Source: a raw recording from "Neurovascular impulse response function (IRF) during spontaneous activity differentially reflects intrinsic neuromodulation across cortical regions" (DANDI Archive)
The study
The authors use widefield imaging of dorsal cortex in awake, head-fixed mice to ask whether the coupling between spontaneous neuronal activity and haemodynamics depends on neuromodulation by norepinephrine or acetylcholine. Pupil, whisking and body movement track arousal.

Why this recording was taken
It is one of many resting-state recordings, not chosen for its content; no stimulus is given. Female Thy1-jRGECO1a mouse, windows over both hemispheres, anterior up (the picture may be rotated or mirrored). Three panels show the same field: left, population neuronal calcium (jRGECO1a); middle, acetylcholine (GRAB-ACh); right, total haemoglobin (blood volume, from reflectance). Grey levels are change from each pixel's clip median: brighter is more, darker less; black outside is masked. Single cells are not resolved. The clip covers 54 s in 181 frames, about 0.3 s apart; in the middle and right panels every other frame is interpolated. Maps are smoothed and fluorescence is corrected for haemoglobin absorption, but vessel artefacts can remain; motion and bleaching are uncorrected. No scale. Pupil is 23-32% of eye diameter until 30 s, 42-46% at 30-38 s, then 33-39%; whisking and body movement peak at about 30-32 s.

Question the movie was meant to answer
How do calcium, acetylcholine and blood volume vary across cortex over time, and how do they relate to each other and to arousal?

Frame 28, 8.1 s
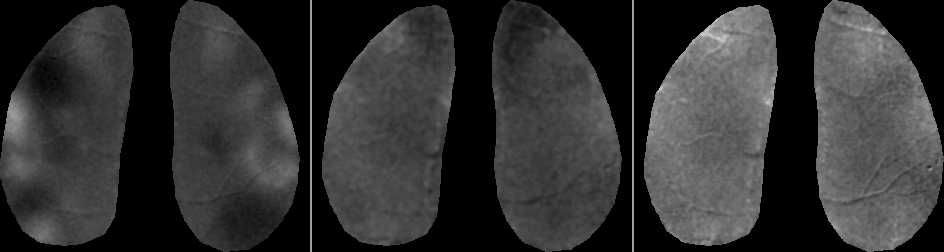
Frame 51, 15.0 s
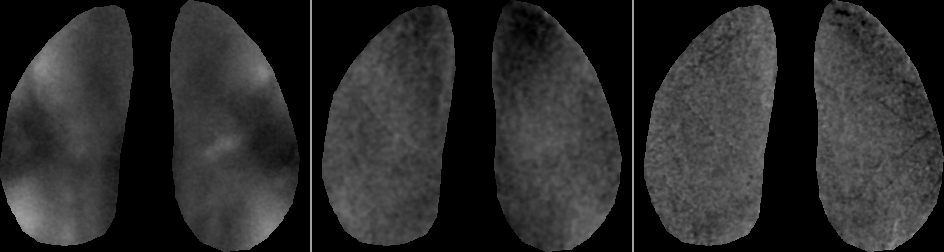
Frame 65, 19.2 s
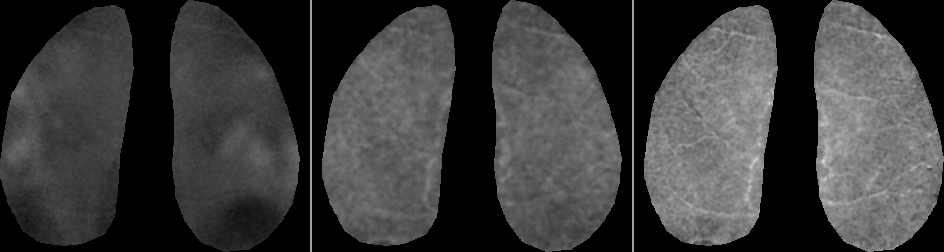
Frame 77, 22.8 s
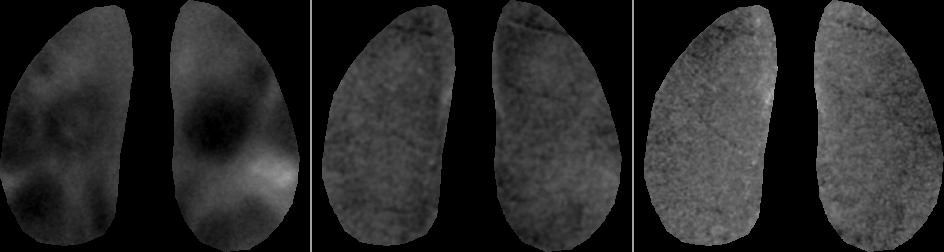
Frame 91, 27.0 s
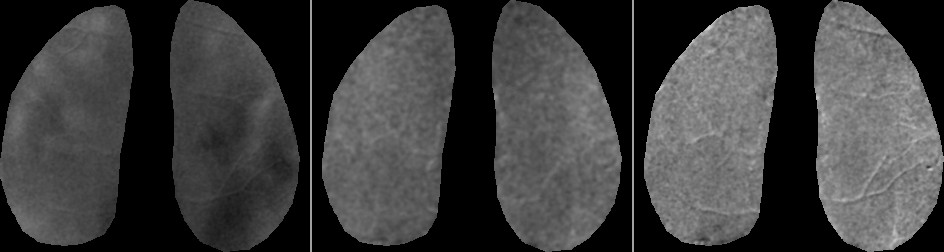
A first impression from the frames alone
Weak acetylcholine-channel patches sit on lateral calcium foci, while the much stronger central calcium burst leaves no equal imprint. Seen: beyond the medial frontal pulses, faint bright patches in the GRAB-ACh map match lateral calcium foci. At 47.7-48.0 s the two patches and the darker diagonal band between them seem to copy the left calcium map. At 29.1 s central calcium is among the strongest of the movie, yet GRAB-ACh is raised frontally with no matching central focus. Simple bleed-through from jRGECO1a should be largest there. Inference: lateral cortex may receive local cholinergic release (basal forebrain subgroups or local cholinergic interneurons), or the green channel may carry flavoprotein autofluorescence or a correction residue that is offset by haemoglobin in central cortex.

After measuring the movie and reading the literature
Acetylcholine-channel patches are probably calcium-indicator bleed-through
Faint patches in the acetylcholine picture that copy the calcium picture are real and recur in all six movies examined, but they look more like a small fraction of the red calcium signal leaking into the green channel than like local acetylcholine release, although the control that would settle this was not available.

What is untested comes first: no mutant-sensor, GRAB-free or raw uncorrected recording was available, so the cause of these patches is inferred.

The first reader saw faint spots in the acetylcholine picture lying over lateral calcium spots, and argued against bleed-through because the central calcium burst at 29.1 s left no mark. The spots are real. On measured frames only, the fine pattern of the acetylcholine channel follows calcium with r 0.304 against a null maximum of 0.041, and 5 of 5 measured frames standing for the named moments are in the top few per cent of mismatches. The calcium-locked slope is positive in 6 of 6 movies from 4 mice, weakest in Thy1_293.

The central argument fails at burst onset. Every other acetylcholine frame is an average of its neighbours, and the 29.1 s frame is half pre-burst. Across the measured frames spanning onset, the central signal rises by 0.80 and 0.53% relative to its surround. Against this, later in the burst the right central signal does not fall with calcium. The reader was right that the response is unequal: central gain is about half of lateral, in 3 of 3 movies of one mouse.

Bleed-through of blue-excited red indicator is the best single account, about 70%. Rises and dips are copied equally, only the same site matters and not its mirror image, a norepinephrine-sensor mouse shows it more weakly, and a gain map from two other recordings predicts this one with gain 1.03. A published jRGECO1a/GRAB-ACh system reports 3-9% of such crosstalk, uncorrected.

Several results weaken it. Timing excludes a decay of 0.5 s or more relative to calcium in the movies of Thy1_207 and Thy1_260, but not 0.2 s; in Thy1_260 the tail is more than zero. jRGECO1a is itself slow, so a similar sensor driven by the same events would look instant. The whole-field acetylcholine signal is also almost tail-free with a slope of 0.46-0.54 in Thy1_207, too large for crosstalk, so timing alone is not specific. The dose curve flattens at large calcium, most in the norepinephrine movie. Slopes exceed the published 3-9%, though they depend on an unmeasured brightness ratio. Shared haemoglobin correction noise (10%) and fast local release (12%) therefore remain open.

Averaging and interpolation cannot make the match, but did make the 29.1 s mismatch look decisive. The channel also follows blood volume (0.94% per uM), so vessel-shaped signal at 30-33 s should not be read as transmitter. Nothing beyond a regional gain difference in one mouse is left as new compared with PMC11177117. The source paper could not be read.

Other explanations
(a) Local, activity-locked acetylcholine release: about 12%. For: regional gain, slight early-calcium weight in other6 and other3, residual r about 0.2 at frames 51 and 101, published physiological ACh-Ca covariance. Against: symmetric for dips, same sign with GRAB-NE (1 mouse), no tail of 0.5 s or more in 4 movies. Not excluded if fast.
(b) Common-mode noise: both fluorescence channels corrected with the same haemoglobin maps, or shared motion: about 10%. For: large tail-free whole-field slope and flattening dose in GRAB-NE. Against: slope persists across calcium bins of 1-3%, far above such noise by inference; patches match calcium foci. Raw uncorrected channels were not available to test it.
(c) Flavoprotein autofluorescence: about 5%. Expected slower (established knowledge); not directly tested.
(d) Haemoglobin residue as such: about 3%. Hb follows calcium by 0.9-1.2 s; the GRAB link peaks at lag 0 and survives HbT regression (oxy- and deoxyhaemoglobin separately could not be regressed). It is, however, a strong separate component: 0.94 GRAB% per uM.
(e) Interpolation, smoothing or clip-median subtraction: cannot create the lag-0 link (measured frames; time-shift null), but interpolation did create much of the 29.1 s mismatch.

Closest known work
Nearest, opened: PMC11177117. Same: Thy1-jRGECO1a with GRAB-ACh3.0, 470/565-nm excitation; states 3-9% jRGECO1a contribution varying in time and space, left uncorrected, and names a mutant sensor as the control. Differs: no gain map across cortex, no spatial patches; judges correction of little benefit. Left as new: only a regional gain difference, in one mouse.
PMC6181368 (opened): Thy1-jRGECO1a expression varies by line, region and layer, though line GP8.20 is relatively homogeneous; the line used here is not stated in the record.
PMC13251989 (word search only; no match): different ACh dynamics in sensory and prefrontal cortex; not a test.
PMC7360370, PMC6872593, PMC7029879 (not opened; abstracts): local cortical ChAT neurons.
PMC7606762 (sensor paper) not in the collection, so sensor decay was not checked in print.

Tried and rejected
29.1 s mismatch as proof against bleed-through: rejected, GRAB frame 98 is interpolated. Haemoglobin lag as cause: rejected. Bilateral or diffuse release matching the homotopic site: rejected, mirror coefficient about 0. My first kinetic control used one noise shift and my first report quoted its range wrongly; it is replaced by the 12-shift version, which excludes decays of 0.5 s or more in Thy1_207 and Thy1_260 but not 0.2 s, and is uninformative in Thy1_293 and imprecise in the GRAB-NE movie. Small early-lag weights also appear in other5 and other4 at -0.6 to -1.2 s (0.007-0.014) and a small negative one at +0.3 s in this movie (-0.016). Medial frontal gain is unstable (0.106, 0.054, -0.005); no claim. Regional autocorrelation did not separate regions.

